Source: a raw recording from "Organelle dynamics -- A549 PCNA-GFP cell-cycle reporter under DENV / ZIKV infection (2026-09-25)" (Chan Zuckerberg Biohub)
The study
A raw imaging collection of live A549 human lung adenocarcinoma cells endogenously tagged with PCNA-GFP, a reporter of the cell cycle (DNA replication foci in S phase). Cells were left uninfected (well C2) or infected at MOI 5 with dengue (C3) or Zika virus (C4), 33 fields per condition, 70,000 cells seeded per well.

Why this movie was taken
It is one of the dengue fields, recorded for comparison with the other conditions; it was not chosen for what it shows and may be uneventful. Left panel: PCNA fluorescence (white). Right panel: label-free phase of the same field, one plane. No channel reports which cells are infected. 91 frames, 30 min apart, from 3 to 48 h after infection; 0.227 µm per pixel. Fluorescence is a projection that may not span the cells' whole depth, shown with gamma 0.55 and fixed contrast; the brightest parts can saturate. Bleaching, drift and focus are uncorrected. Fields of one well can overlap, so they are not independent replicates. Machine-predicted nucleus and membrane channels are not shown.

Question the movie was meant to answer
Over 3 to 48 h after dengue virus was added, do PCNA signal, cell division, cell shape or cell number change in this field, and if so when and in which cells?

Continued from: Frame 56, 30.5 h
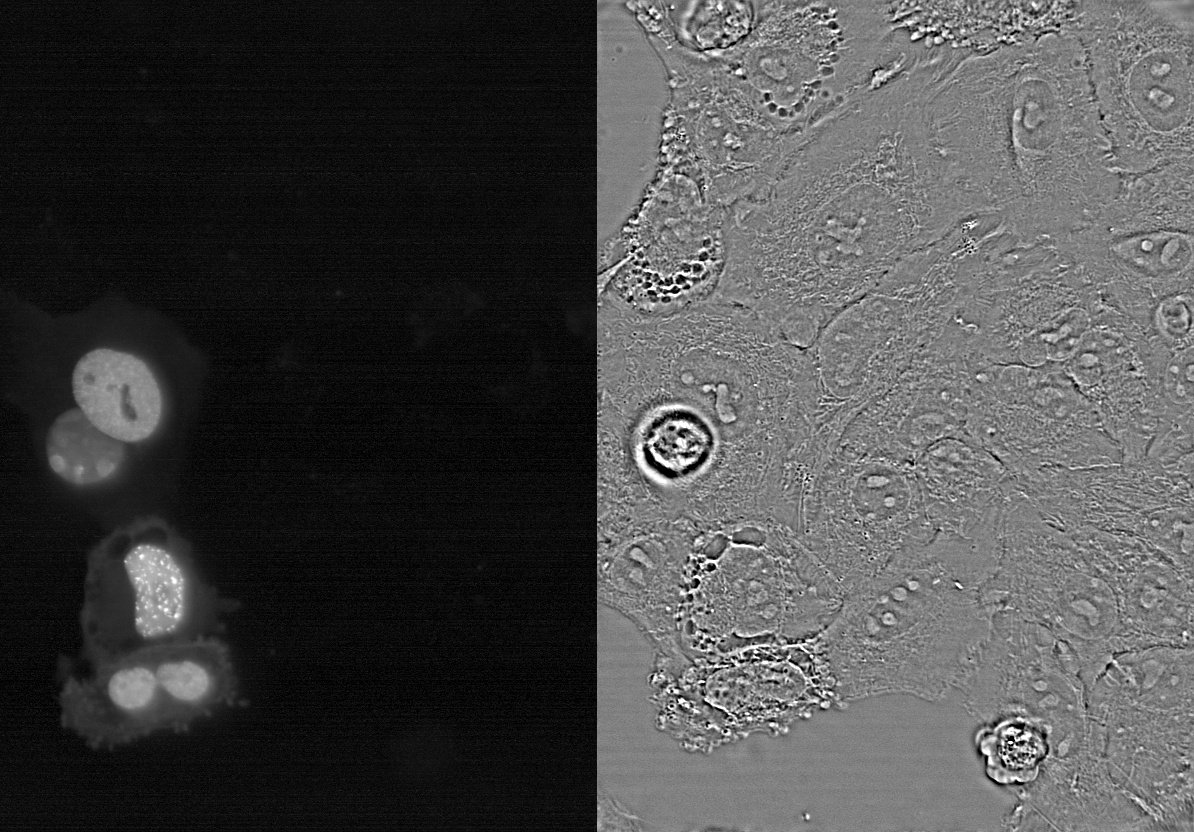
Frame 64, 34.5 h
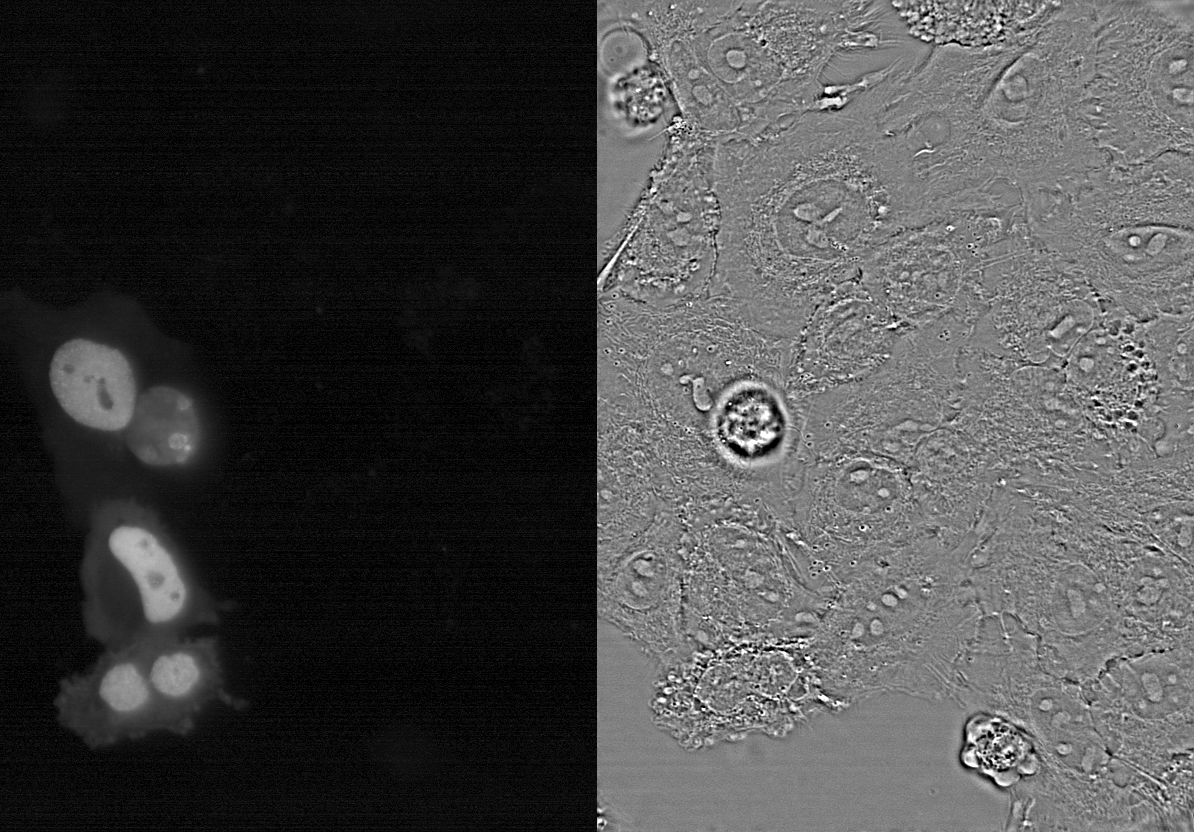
The upper cell of the lower labelled pair finishes replicating its DNA. Its coarse PCNA foci are dense at 31 h, much sparser by 32 h and gone by 34 h, leaving smooth PCNA around nucleoli, as expected when the last forks unload the clamp and the cell enters G2. S phase therefore lasted about 22–23 h: slow, but not permanently stalled as I suggested. In its neighbour, the two lobes look separate by 32 h, though a thin bridge could persist. PCNA never dispersed, so this is nuclear fragmentation without mitosis.

Vacuolation proves largely reversible: the vesicles clear from this cell and the upper-left cells by about 32 h. Others appear transiently in an upper-middle cell and, by 34–34.5 h, in one at the right, favouring recoverable membrane or fluid stress over a direct path to death; its link to dengue is unknown.

An unlabelled mid-patch cell rounds at 33 h, and two flattening cells lie there by 34 h, fitting division. The apoptotic sphere travels around the survivor's nucleus, still retaining PCNA.

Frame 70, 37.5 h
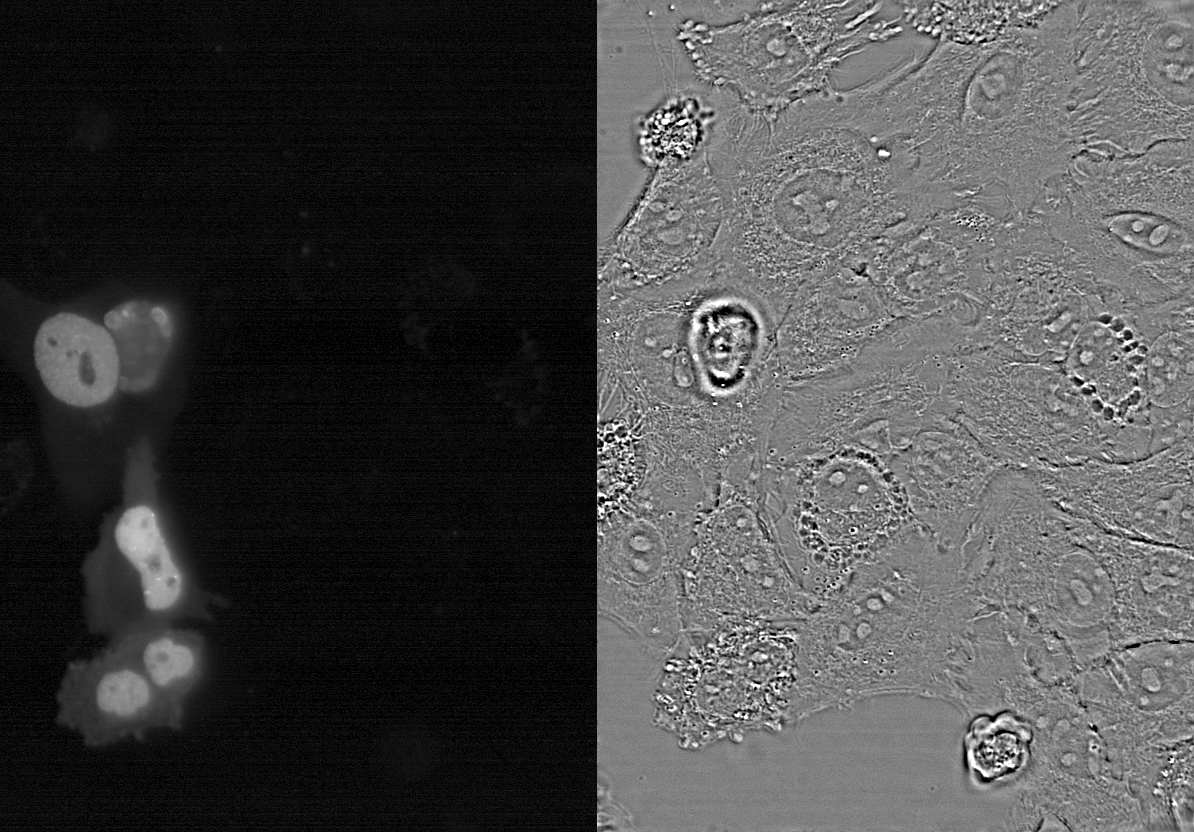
Perinuclear vacuolation now builds in several unlabelled cells at once. In the right-hand cell, the crescent of vesicles becomes a near-complete ring around the nucleus by 35.5 h and still holds large vacuoles at 37.5 h. Two more cells, one in the lower middle of the patch and one at its left edge, fill with vesicles from about 37 h. Swollen ER, endosomes or lysosomes could all look like this. The later clustering is compatible with dengue-induced membrane stress, but culture stress remains possible, and none of these three cells visibly collapses.

In the upper cell of the lower labelled pair, a few sharp PCNA puncta appear in an otherwise smooth nucleus from about 36 h. They may be repair or residual replication sites, so my "gone" may have overstated complete replication. The cell extends an arm toward the survivor. Its fragmented neighbour's right nuclear lobe becomes notched by 37.5 h, suggesting continued deformation.

The survivor keeps fine speckles, while the apoptotic body elongates beside its nucleus. No clear division occurs.

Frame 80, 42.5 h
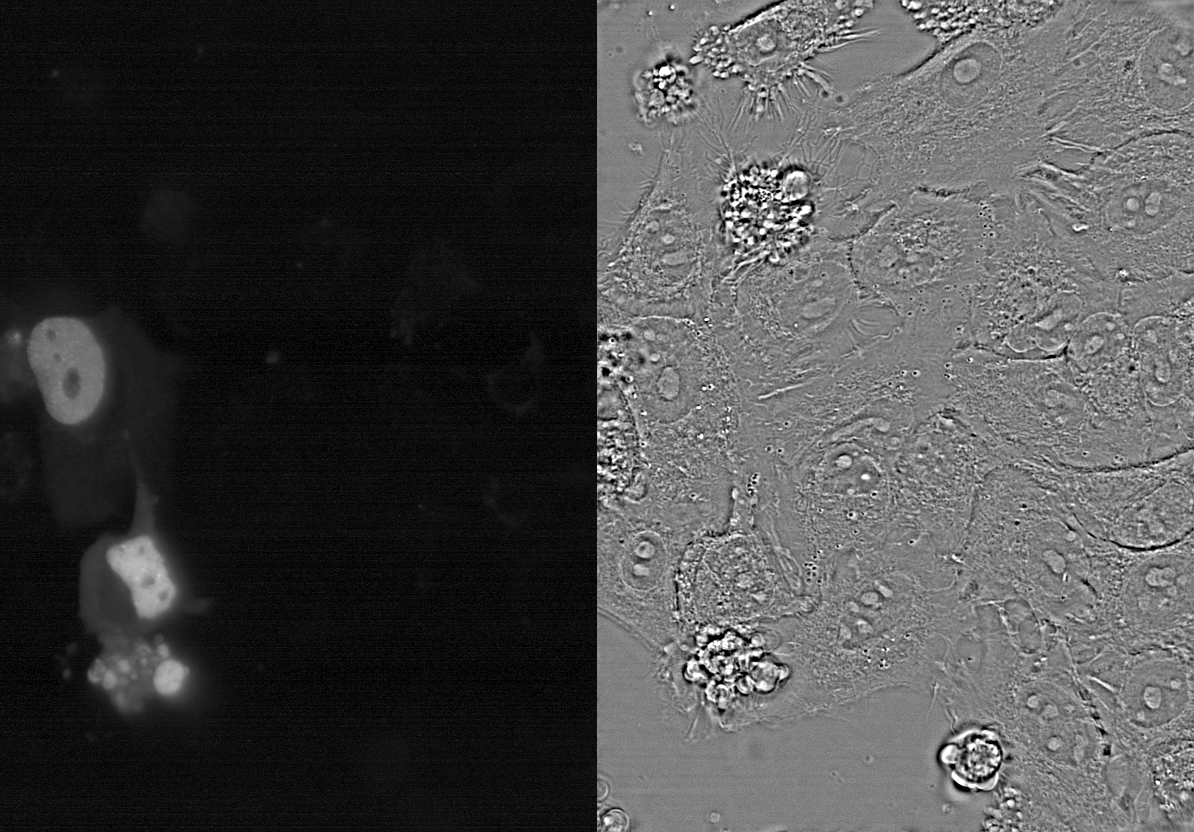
Two more cells die, each collapsing within about half an hour. The first, at upper left, is flat at 39 h and a blebbing mass on retraction fibres at 39.5 h, probably by apoptosis. It is the upper-middle cell that carried a ring of vacuoles at 31–32 h and then looked normal, so recovery from vacuolation did not protect it. The lower labelled cell, whose left nuclear lobe became deeply cleft from 40 h, is still flat at 42 h and contracts into blebs by 42.5 h. Its PCNA now fills one compact nuclear body and many small fragments or blebs, fitting apoptosis. It had left S phase long before and never visibly entered mitosis, so its lobed nucleus may have reflected earlier damage.

Vacuoles clear from the right-hand and lower-middle cells by about 39 h without collapse. Vacuolation can therefore reverse, but may still mark a cell under lasting stress. The upper labelled neighbour, which also vacuolated earlier, stays alive and near-smooth, with a few puncta, probably in prolonged G2, while its arm thins.

The old apoptotic sphere crosses the survivor's nucleus toward its outer side, and the nucleus becomes indented there, compatible with carriage on or inside that cell. No clear division occurs. Later deaths fit dengue cytopathology, but infection remains unassigned.

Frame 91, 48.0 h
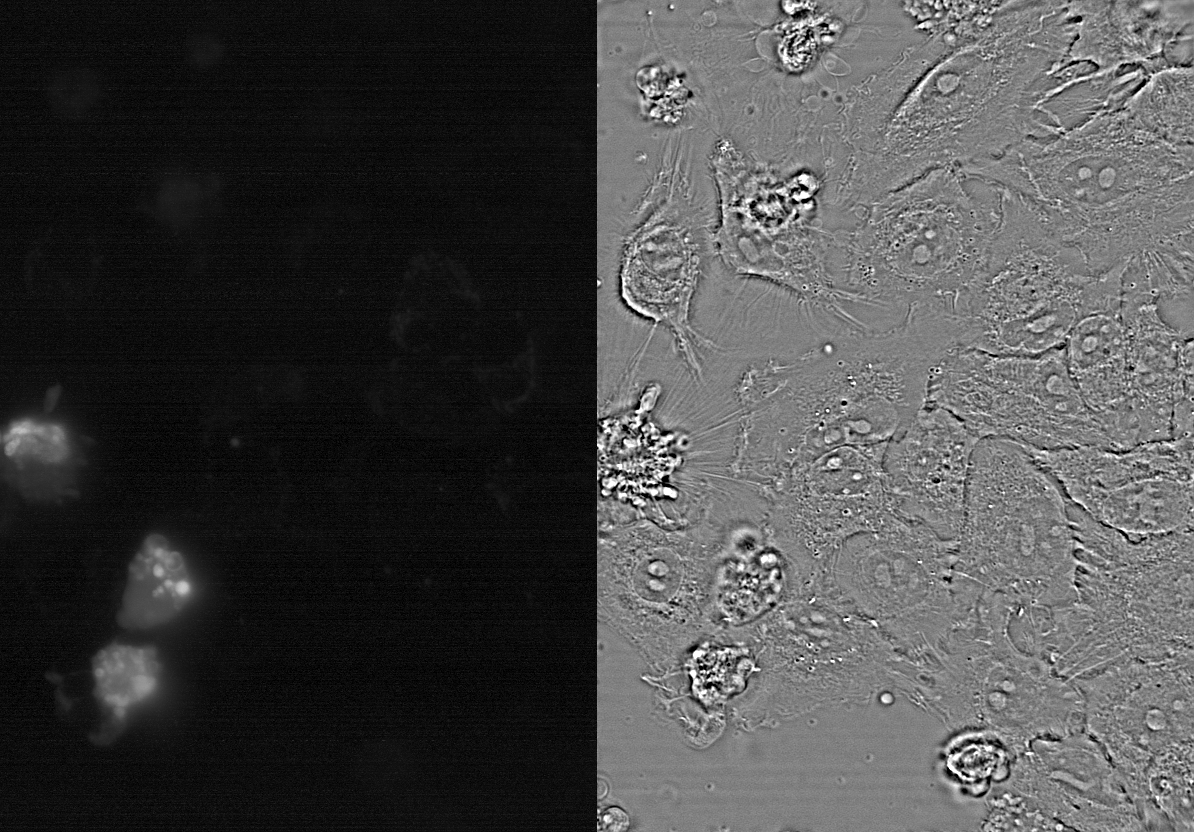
Death now takes the remaining labelled cells. The upper cell of the lower pair, still near-smooth and probably in G2, collapses between 42.5 and 43 h. Its PCNA splits into bright compact bodies among blebs, then the remnant compacts but retains diffuse PCNA, fitting apoptosis without complete membrane rupture. The survivor stays flat and smooth through 47.5 h, then within half an hour contracts into a spiky, blebbed mass on long retraction fibres with clumped PCNA, probably early apoptosis. All four labelled cells followed in view have thus collapsed, none after a visible mitosis.

At the top, an unlabelled cell rounds at 43 h and later balloons, suggesting death; it had carried a dense vesicle ring at 28.5–30.5 h. Two others on the left retract by 48 h, opening gaps, one of them probably the edge cell vacuolated at 30.5 h. The four cells vacuolated at 28–32 h have thus collapsed or retracted 8–17 h later, suggesting lasting damage despite apparent recovery. The later-vacuolated right-hand and lower-middle cells stay flat.

Some cells still divide: a lower-middle cell contracts at 44.5 h, forms two joined bodies at 45 h and re-flattens by 46 h, and a second at lower right probably does the same at 44.5–45.5 h. Late, clustered death is compatible with dengue cytopathology, but infection status is unknown.

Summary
These A549 cells crawl, copy their DNA, divide and sometimes die, with PCNA reporting replication in the few clearly labelled cells. Early on, a blebbed, labelled body re-spreads (5–9 h) and is most likely two apposed sister cells born just before filming. PCNA gathers into replication foci in an upper nucleus by 6.5 h, in both sister nuclei by 10.5–11 h, and in the other labelled pair by 14.5–15 h. Unlabelled neighbours round, divide and re-flatten, most clearly at 16–17, 21.5–22 and 25.5–26 h, with two probable divisions as late as 44.5–46 h.

One labelled cell dies at 23.5–24 h, probably by apoptosis. From about 28 h, several cells fill with vacuoles, which mostly clear within hours. One labelled nucleus keeps foci until about 32–34 h, while its neighbour's becomes lobed without mitosis. The remaining labelled cells collapse at 42–42.5, 42.5–43 and 47.5–48 h. Unlabelled cells also collapse (27.5, 39.5 and 43 h) or retract, opening gaps on the patch's left side, while many flat cells survive on the right.

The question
The movie answers this partly. PCNA changes from smooth (3 h) to focal (from 6.5 h in one nucleus, 10.5–32 h in others), as expected for S phase, then becomes clumped or diffuse in dying cells. I count about seven clear or probable divisions between 11 and 26 h, one from then until 44 h (33–34 h), and two at 44.5–46 h, all in unlabelled cells; in one small field this lull is only suggestive. Cell shape changes through vacuolation from about 28 h and through collapse: seven cells, two by 27.5 h and five from 39.5 h. Net cell number was not counted: divisions add cells, while deaths thin the left side.

In sampled frames of three uninfected fields from a neighbouring well, cells kept dividing to near confluence and no comparable clustered collapse was seen, whereas two other dengue fields of this well also gathered collapsed cells from about 22–26 h. This fits dengue cytopathology, and in A549 cells dengue induces ER-stress signalling from about 24 h (PMC2045667). But fields of one well can overlap, each condition is one well, and no marker shows infection, so no single cell's fate can be assigned to the virus.

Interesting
1. Probable sister cells started S phase within half an hour, yet one looked smooth by 17–18.5 h while the other kept foci for about 22 h. HeLa cells average about 7 h, and mild replication stress roughly doubles that (PMC3447815); two labelled cells in an uninfected field here took roughly 10–12 h. Replication stress in the slow cell is therefore plausible. Defocus explains only part of the other cell's early loss of foci. EdU pulses, γH2AX staining and z-stacks would test it.

2. All four labelled cells followed in view died without visible mitosis, while unlabelled neighbours divided. Labelled cells in the sampled uninfected fields divided and survived, which argues against PCNA-GFP itself being lethal. G2 arrest may precede death, or infection may differ between cells. Four cells, probably including sisters, make weak evidence. Lobed nuclei also occur in an uninfected field, so they are not specific to infection. Caspase and dengue NS3 or E staining would help.

3. Perinuclear vacuoles formed and cleared, but the four cells vacuolated at 28–32 h collapsed (39.5, 43 and 43 h) or retracted (48 h) later, while two that vacuolated at 34–39 h were still flat at 48 h. Vacuolation may mark cells already under lasting stress. Clusters of dark vesicles also appear in uninfected fields, so vacuoles alone do not reveal infection. ER and LAMP1 reporters, a dextran uptake assay and dsRNA staining would identify them and test a link to infection.

